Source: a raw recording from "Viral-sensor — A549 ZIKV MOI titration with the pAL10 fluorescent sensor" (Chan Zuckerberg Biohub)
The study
Live A549 human lung adenocarcinoma cells carrying the fluorescent Zika-virus sensor pAL10 were filmed on a Dragonfly confocal, in one uninfected control well and three wells infected at MOI 0.2, 1 or 5, with 16 fields per well. The collection is part of a viral-sensor timelapse effort. Nobody chose this field for what it shows.

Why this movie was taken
It is one field of the MOI 5 well (04). Left: pAL10 fluorescence (white). Right: label-free phase of the same field, one plane. From general knowledge, not the record: such sensors are anchored in the endoplasmic reticulum and are designed to move into the nucleus once cut by the viral protease. There are 100 frames, 30 min apart, 0 to 49.5 h after the first frame; time since infection is not recorded. 0.412 µm per pixel. Fluorescence is a projection that may not span the cells' whole depth, reduced in size, at gamma 0.7 and fixed contrast; the brightest parts can saturate. Bleaching, drift and focus are uncorrected. Fields of one well may overlap.

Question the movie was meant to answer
Do the sensor's brightness and distribution, and the cells' appearance, change over time at this virus dose, and if so when and in which cells?

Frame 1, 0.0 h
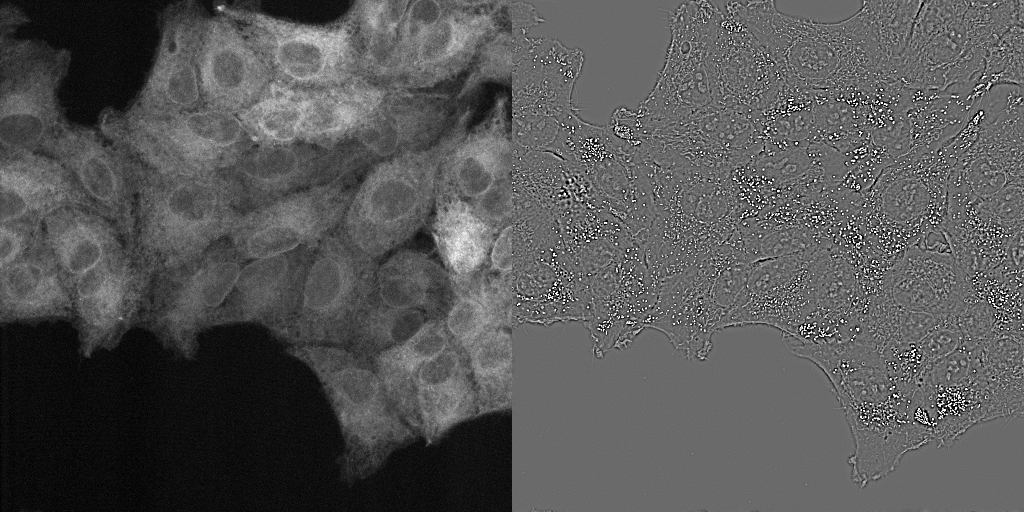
These A549 lung epithelial cells carry pAL10, a sensor that probably sits in the endoplasmic reticulum (ER) membrane, where Zika virus also translates its polyprotein and builds its replication compartments. The viral protease NS2B-NS3 works at that membrane. By general design, its cut should free the fluorescent part of such a sensor to enter the nucleus, so a nucleus brightening relative to its cytoplasm would report protease activity in that cell. At MOI 5 nearly every cell should meet virus, but cells may still differ in when infection takes hold.

For now the sensor looks largely uncut. pAL10 fills a fine reticular cytoplasm and outlines many nuclei with a thin rim, as expected for ER continuous with the nuclear envelope, while most nuclear interiors stay dimmer than the surrounding cytoplasm. The faint signal inside them may be out-of-focus ER or a little free sensor. Brightness varies between neighbours, probably through expression level and cell thickness; one compact, very bright cell hides its nucleus and cannot be classified.

The cells form a flat, cohesive sheet with spread edges facing open substrate. Phase shows intact nuclei with nucleoli and clustered refractile granules, possibly lipid droplets or lamellar bodies, and no widespread rounding or detachment.

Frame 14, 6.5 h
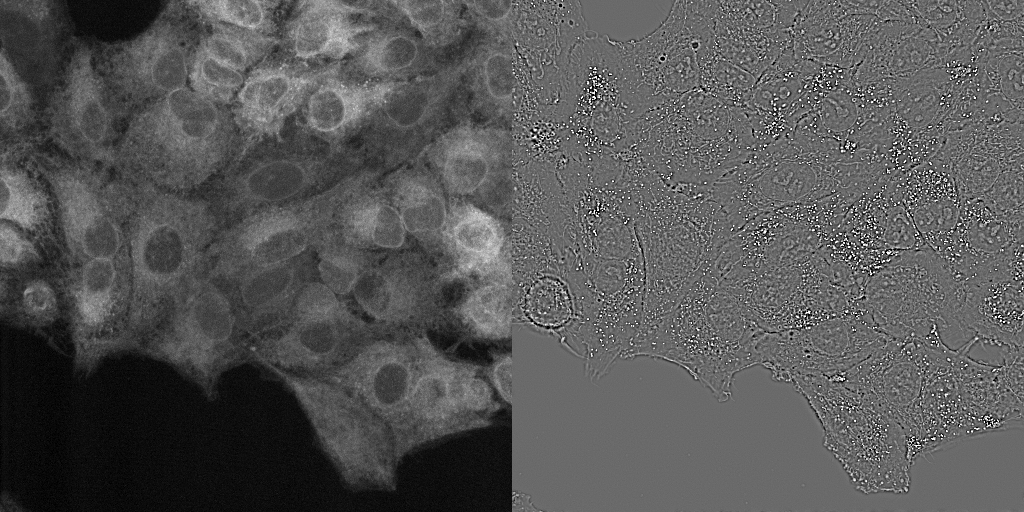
The cells are still cycling, and there is no convincing sign of sensor release. By 2 h at least two cells have rounded up. Their nuclear rims are gone, and pAL10 surrounds a dark central zone, probably where condensed chromosomes and spindle exclude the ER into which the nuclear envelope has merged. By 3 h pairs of small daughters sit in their places, and they flatten slowly afterwards with rimmed nuclei. Another large cell has also divided by 2 h. A cell near the bright one is rounded on retraction fibres at 5.5 h, probably in mitosis too. The newly rounded cell at the opposite side of the sheet at 6.5 h could be dividing or dying.

Several daughter nuclei nearly match their cytoplasm, but these cells are small and thick, so overlying ER could explain it. Most other nuclei remain darker than their cytoplasm, varying somewhat with focus. The bright, compact cell has now revealed a rimmed nucleus no brighter than its surroundings. Infection has evidently not stopped division here, though which cells are infected remains unknown.

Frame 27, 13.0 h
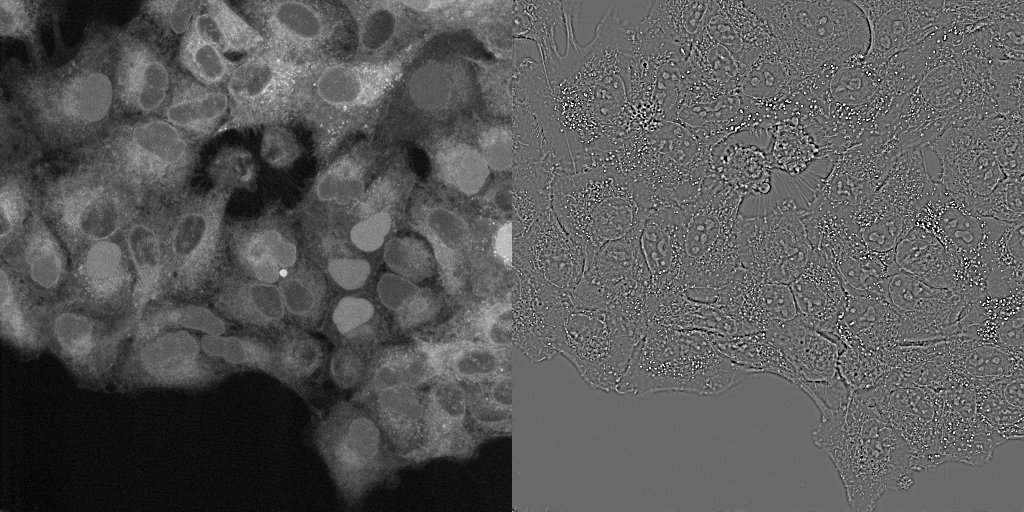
Some cells now appear to be cutting pAL10, so Zika protease activity has probably reached detectable levels in them. Around 10 h, a few nuclei among the small cells right of centre equal or slightly exceed their cytoplasm. Two of them reach about 1.8 and 2 times its brightness by 13 h, as expected if the freed fragment leaves the ER and accumulates in nuclei. The compact, very bright cell is also among the early responders: its rimmed nucleus fills by about 12–12.5 h and soon outshines every other. Cells toward the left side of the sheet follow between 12 and 13 h, while many neighbours keep dark, rimmed nuclei. This asynchrony probably reflects when each cell's infection took hold. The first responders include the small daughters whose nuclei already matched their cytoplasm, but that ratio was still close to one at 9–9.5 h and just-divided uninfected cells can look alike, so the early match need not have been release.

The responding cells remain attached, though one or two nuclei are already notched by 12–13 h. Other cells keep dividing: the one rounded at 6.5 h probably produced two daughters by 7.5 h, and a large flat cell is replaced at 13 h by a rounded pair on retraction fibres. Two uninfected fields of the same experiment show no such nuclear filling, which supports viral cleavage.

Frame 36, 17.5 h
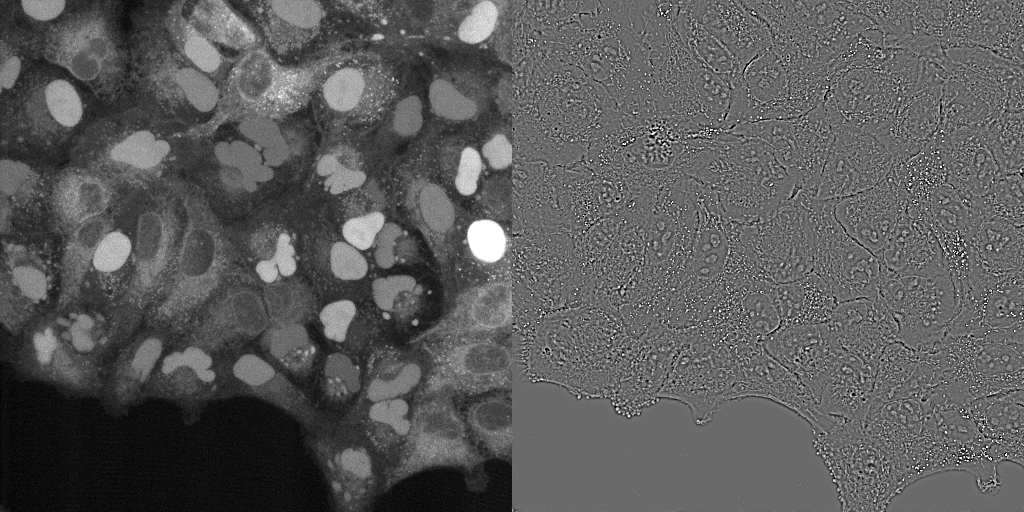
Sensor release now spreads through most of the sheet, probably as Zika protease activity rises in cell after cell. Many nuclei that were dark and rimmed at 13 h fill with pAL10 by 15–17.5 h, while their reticular cytoplasm dims. A few cells, including an elongated neighbouring pair left of centre, keep dark, rimmed nuclei, so they are uninfected, delayed or below detection.

Responding cells also remodel. Several nuclei become notched or lobed around a granular juxtanuclear mass, and bright globules gather there from about 14.5–15 h. In other infected cells, most of the ER collapses into one juxtanuclear viroplasm and the nucleus bends into a bean shape against it (PMC8699624), which is probably happening here; the globules could be nuclear blebs or sensor aggregates.

Division continues even after release has begun. A large flat cell whose nucleus had come to outshine its cytoplasm modestly by 13 h is in mitosis at 14 h, with sensor kept out of a dark central zone, and its two daughters' nuclei fill by 15–16 h. Freed fragment probably passed through mitosis and was re-imported. Another cell, its nucleus still dark, rounds at 15 h. Phase shows no widespread detachment.

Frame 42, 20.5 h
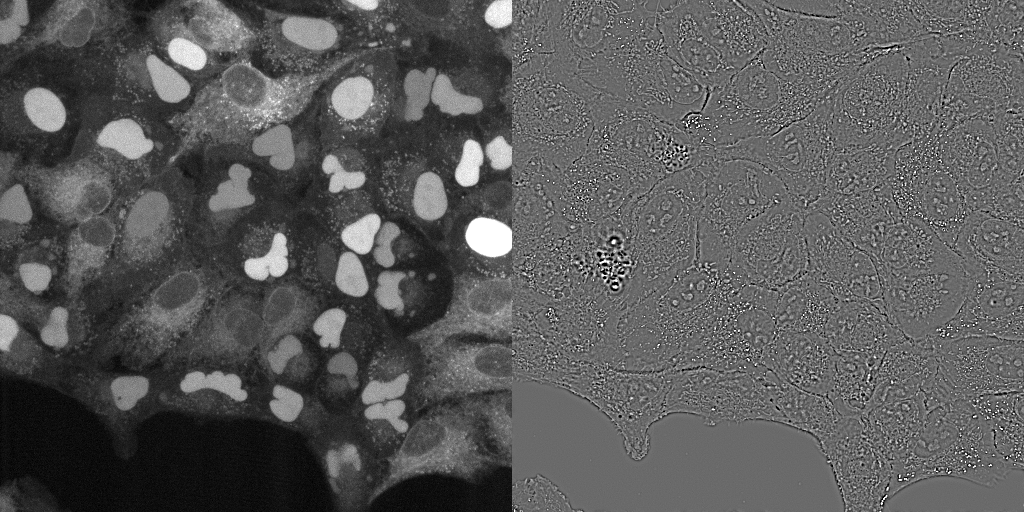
A cell with high nuclear pAL10 now dies, linking probable infection with cell loss for the first time here. At 17.5 h its nucleus is smooth and filled; by 18 h it has shrunk to a sliver beneath a mass of granular blebs, and by 18.5 h its nuclear signal has gone. Blebbing and shrinkage suggest apoptosis, with the sensor lost through membrane rupture or as the body lifts away. Neighbours close the dark gap by about 19.5–20 h, while the debris remains on the sheet and develops large vesicles. A granular mass elsewhere has been in place since about 12 h and lies over a responder whose nucleus stays intact, so it marks older debris or a granule cluster rather than a death in this interval.

The elongated pair has diverged: one nucleus matches its cytoplasm by 19 h and exceeds it by 20 h, so that cell was delayed rather than resistant. Its partner, two small adjoining cells and several others remain rimmed.

In a cell near the free edge, clustered globules give way to one compact nucleus by 19 h, favouring reversible nuclear lobes over sensor aggregates.

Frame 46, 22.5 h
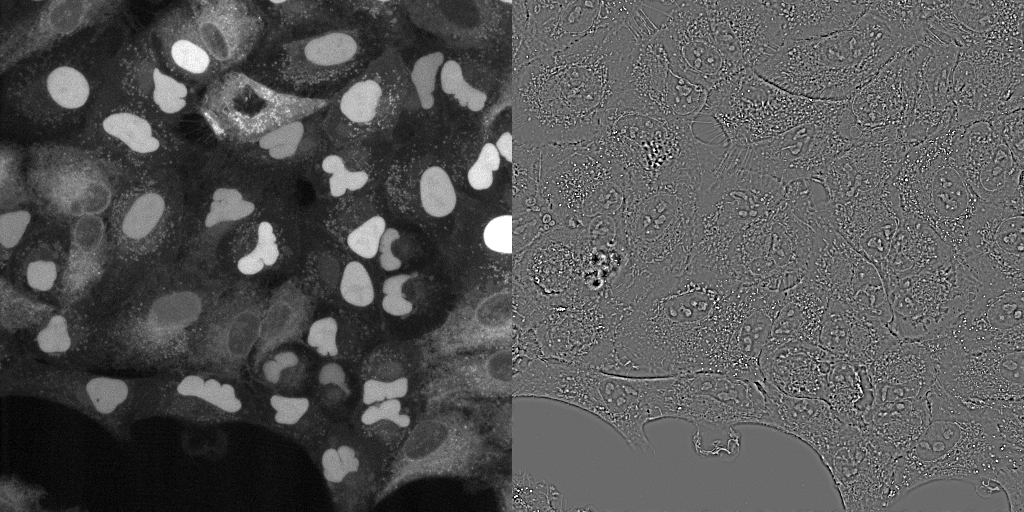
Sensor release reaches one of the remaining holdouts while another enters mitosis, so the sheet is still out of step. The lagging partner of the elongated pair keeps a dark, rimmed nucleus until about 21 h; its nucleus approaches its cytoplasm by 21.5–22 h and exceeds it by 22.5 h as the ER network dims, which suggests delayed viral cleavage rather than resistance. The two small adjoining cells still hold pAL10 outside their nuclei.

The brightest uncut cell draws in its long processes by 22–22.5 h, loses its nuclear rim and surrounds an irregular dark zone with sensor, leaving retraction fibres. This resembles prometaphase, though division is not yet seen.

Remodelling continues in responders: a smooth nucleus near that cell becomes notched by 22 h, and two right of centre curve more tightly around rounded juxtanuclear regions, probably indented by replication-associated membranes. Fine pAL10 puncta persist around cleared nuclei, possibly uncut or degraded sensor in vesicles. No new death is evident.

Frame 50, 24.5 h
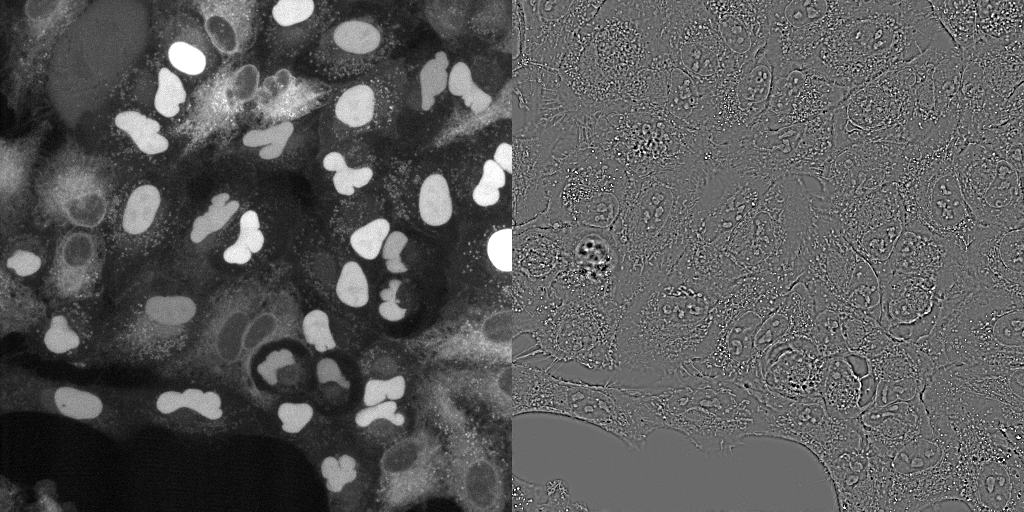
The suspected prometaphase was real: the brightest uncut cell splits into two daughters by 23 h, which respread while still joined to the substrate by retraction fibres. The nuclear envelope reassembles from the ER, with rimmed nuclei visible by 23.5–24 h and darker than the pAL10-rich cytoplasm, so neither daughter shows cleavage yet. By 24.5 h one daughter's nucleus appears as several small rimmed compartments, either lobes or micronuclei from faulty segregation.

A responder near the upper left keeps a smooth, filled nucleus until 24 h; by 24.5 h the released sensor is spread dimly and evenly through an enlarged cell area. Its nuclear envelope has evidently opened, probably at mitotic entry, though rupture before death is possible.

Other responder nuclei become more deeply cleft, including the central one with finger-like lobes. Two cells near the free edge develop sharper dark surrounds, perhaps through contraction or vacuolation. The two small adjoining cells remain uncut.

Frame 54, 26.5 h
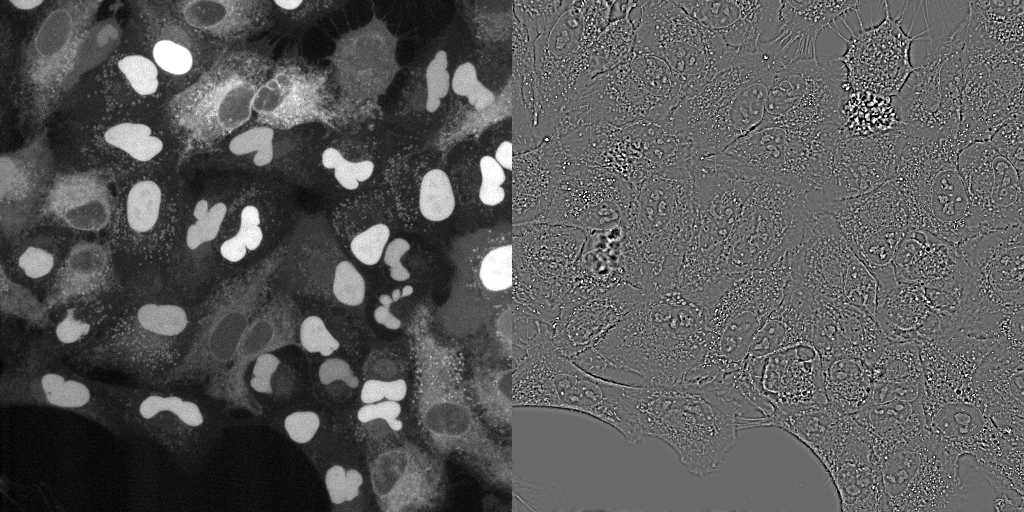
A second cell with high nuclear pAL10 dies, strengthening the link between probable infection and loss. Beside the recent daughters, a filled nucleus persists until 25 h; by 25.5 h it has vanished and the cell has broken into blebs, which gather into a compact granular mass by 26 h, again suggesting apoptosis.

Its neighbour keeps a filled nucleus until 26 h, then at 26.5 h spreads the sensor through a shrunken, granular body on retraction fibres. Its nuclear envelope has probably opened, through mitosis or early death. Right of centre, another responder starts to leak: between 26 and 26.5 h its cytoplasm brightens nearly twofold with weak, even sensor, while its nucleus stays filled but slightly dimmer. The earlier upper-left example contracts and rounds by 26 h. By 26.5 h it has elongated and a small nucleus is refilling inside it, so its envelope is re-forming, as expected of mitotic exit, although only one nucleus is in view.

One crescent nucleus beads into separate-looking lobes, while the dark surrounds near the free edge largely fade, showing that change is reversible. The new daughters, including the multilobed or micronucleated one, and the two small adjoining cells remain uncut.

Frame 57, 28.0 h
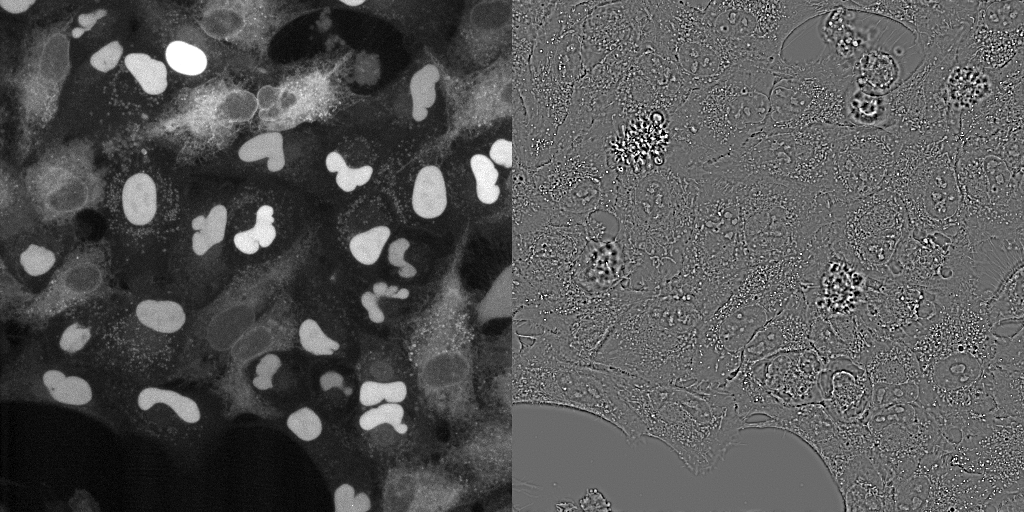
Cell loss accelerates: three more cells with high nuclear pAL10 die within 1.5 h, further tying sensor release to apoptosis-like death. Two filled nuclei, one left of the recent daughters and one in the leaking cell right of centre, vanish between 26.5 and 27 h as their cells break into blebs. A third, near the upper right, dims at 27 h and is gone by 27.5 h. Each leaves a granular mass, while neighbours largely keep the sheet closed.

Nuclear opening can also end differently. In the upper-left responder, the refilling nucleus is compact and bright by 27 h, and a second, lobed filled nucleus, probably its sister's, comes into view beside it by 27.5–28 h, so that cell had entered mitosis rather than died. At the right edge, a very bright nucleus disappears by 27 h as the sensor floods its cytoplasm; that cell then retracts, its fate unresolved. The body on retraction fibres rounds into a smooth sphere by 27 h and looks smaller and rougher by 28 h in a widening gap, still without daughters, so its outcome is also open.

The multilobed daughter nucleus looks nearly single at 27–27.5 h and compartmented again at 28 h, favouring lobes over micronuclei, though focus may contribute. The daughters and two small adjoining cells remain uncut.

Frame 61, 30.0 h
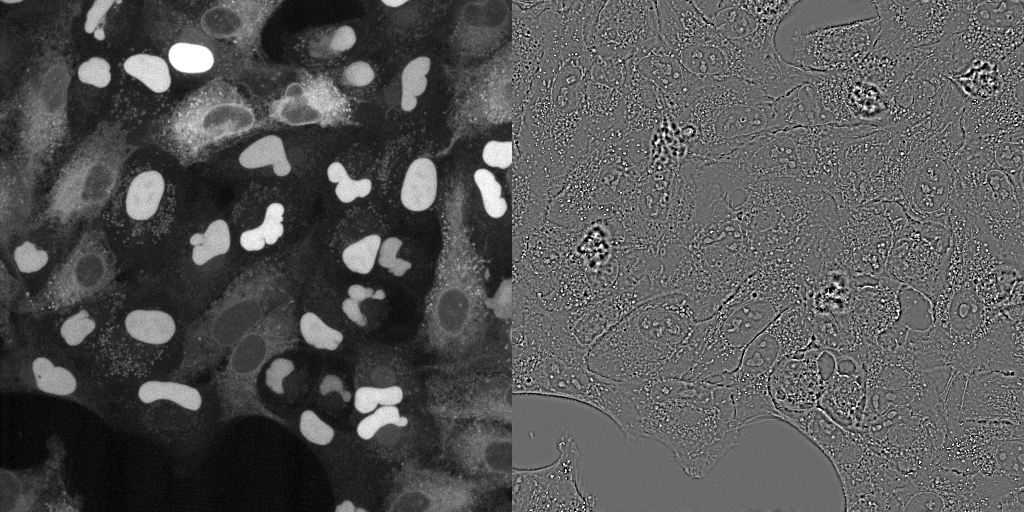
Another cell with released sensor completes mitosis. By 28.5 h two rounded cells occupy the upper gap where the smooth sphere stood, beside the older dead mass, both holding pAL10 diffusely. They spread by 29 h, and their nuclei fill between 29 and 30 h with no conspicuous ER rim. Freed fragment probably survived mitosis and was re-imported as nuclear envelopes re-formed, although new cleavage could add to it. Opening of a responder's nucleus therefore does not by itself signal death. In other work, the few Zika-infected cells seen in mitosis had normal bipolar spindles and cytokinesis (PMC8699624).

No further filled nucleus clearly breaks up here. Earlier apoptotic-looking bodies condense into tighter masses. The opened cell at the right edge rounds at 29.5 h and looks irregular at 30 h, its outcome unclear.

Near the free edge, the cleft-nucleus pair again develops dark surrounds, now with clear blisters in phase, suggesting recurrent vacuolation or blebbing. The bright daughters and two small adjoining cells keep uncut sensor.

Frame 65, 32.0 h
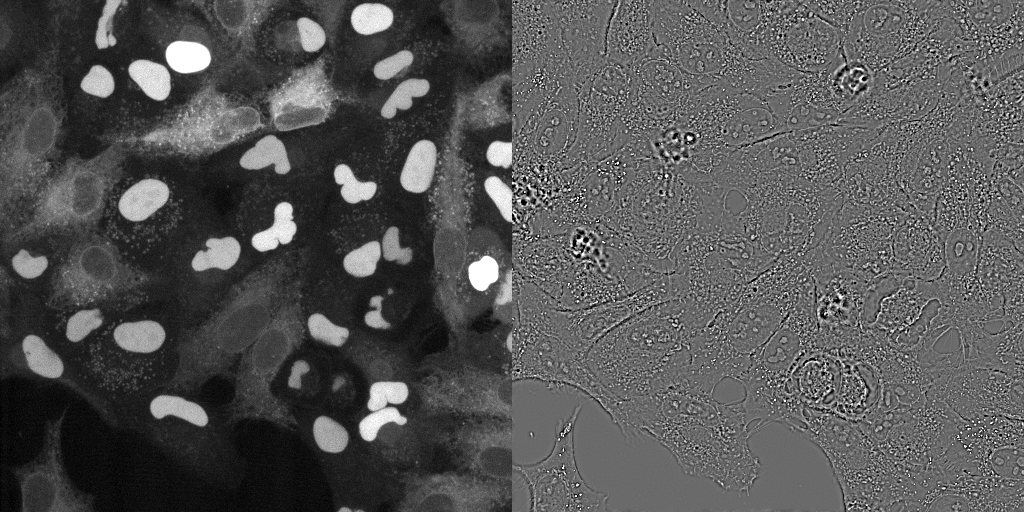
Another cell with released sensor completes division, settling the fate of the opened cell at the right edge. By 30.5 h its diffuse pAL10 surrounds two newly concentrated nuclei; by 31–32 h these outshine a dimming cytoplasm, and one is visible whole as a smoother, compact nucleus. Daughter envelopes have probably re-formed and re-imported soluble fragment within about an hour, faster than fresh cleavage need explain.

In the elongated cell beside them, the nucleus was darker than its cytoplasm at 30 h but nearly matches it by 31–32 h. This may be early release, though its rim persists and changing cell thickness could contribute.

The cleft-nucleus pair near the free edge keeps its dark surrounds, and a nearby cell now resembles them: its lobed nucleus thins to a crescent around a dark zone, while phase shows a granular body bordered by clear space. Vacuolation or contraction has probably spread to it. The bright daughters and two small adjoining cells show no clear cleavage.

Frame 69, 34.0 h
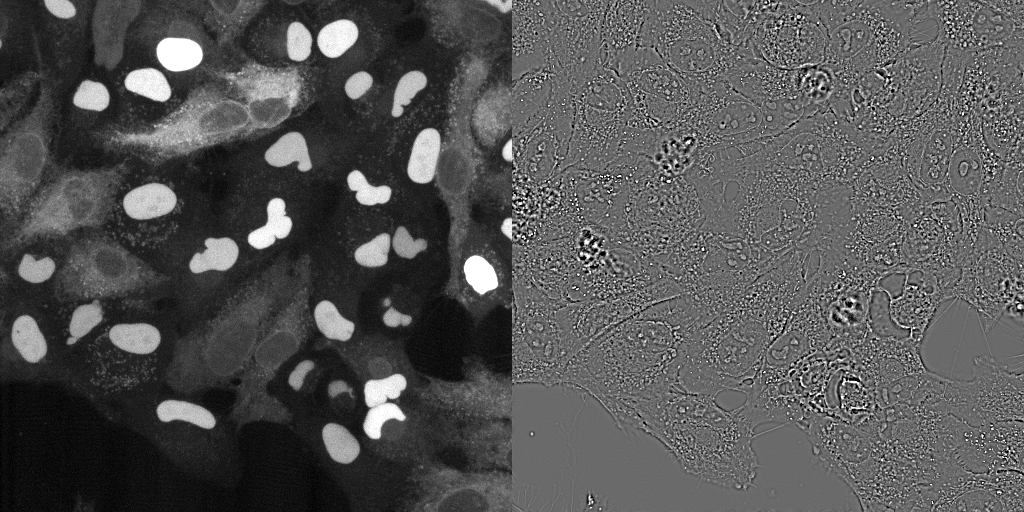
The sheet is now pulling apart in places, and one more cell with released sensor loses its nuclear compartment. The bent, filled nucleus at the upper left persists until 33.5 h, but by 34 h its pAL10 is spread dimly through an elongated cell area. Its envelope has probably opened; mitotic entry and early death both remain possible, since both have followed this change here.

A gap opens below the elongated uncut cell by 33 h and then widens, crossed by fine strands that are probably retraction fibres. That cell's nucleus travels up along its length past neighbouring nuclei, so it is migrating or withdrawing its trailing end. Its rimmed nucleus still does not exceed its cytoplasm, weakening my suggestion of early release.

The two bright daughters draw together, nuclei nearly touching, still rimmed and uncut. In the cell near the vacuolated pair, the crescent nucleus reduces to small lobes, while clear blisters shift and change in phase, suggesting continuing vacuolation or blebbing.

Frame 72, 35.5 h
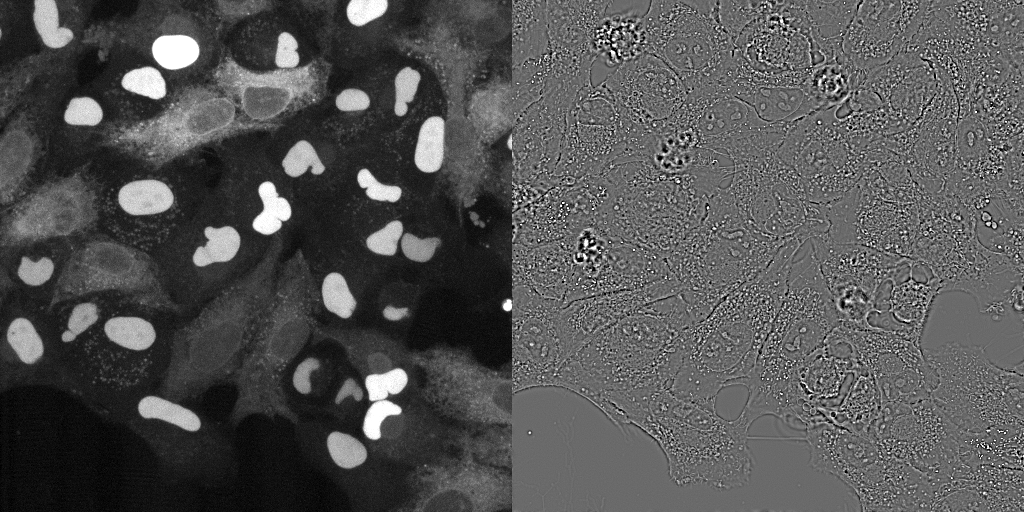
Two more cells with released sensor die. The upper-left cell whose nucleus had opened breaks into blebs by 35 h, leaving a granular mass in phase and no daughters, so that opening led to death rather than completed mitosis. At the right edge, a very bright nucleus, probably from the responder that divided there earlier, becomes ragged by 34.5 h beside a small bright body. By 35 h it has broken into intensely labelled fragments. This suggests apoptotic fragmentation, with bodies that hold sensor for a while before most are lost from view.

The gap there enlarges as the elongated uncut cell draws in its lower process to a thin tail; lost neighbour contacts may contribute.

Near the top, another responder's oval nucleus shrinks and notches by 35–35.5 h inside a dark surround, with a granular body bordered by clear space in phase, so the contraction or vacuolation extends beyond the free edge. The bright daughters respread slightly and, like the two small adjoining cells, remain uncut.

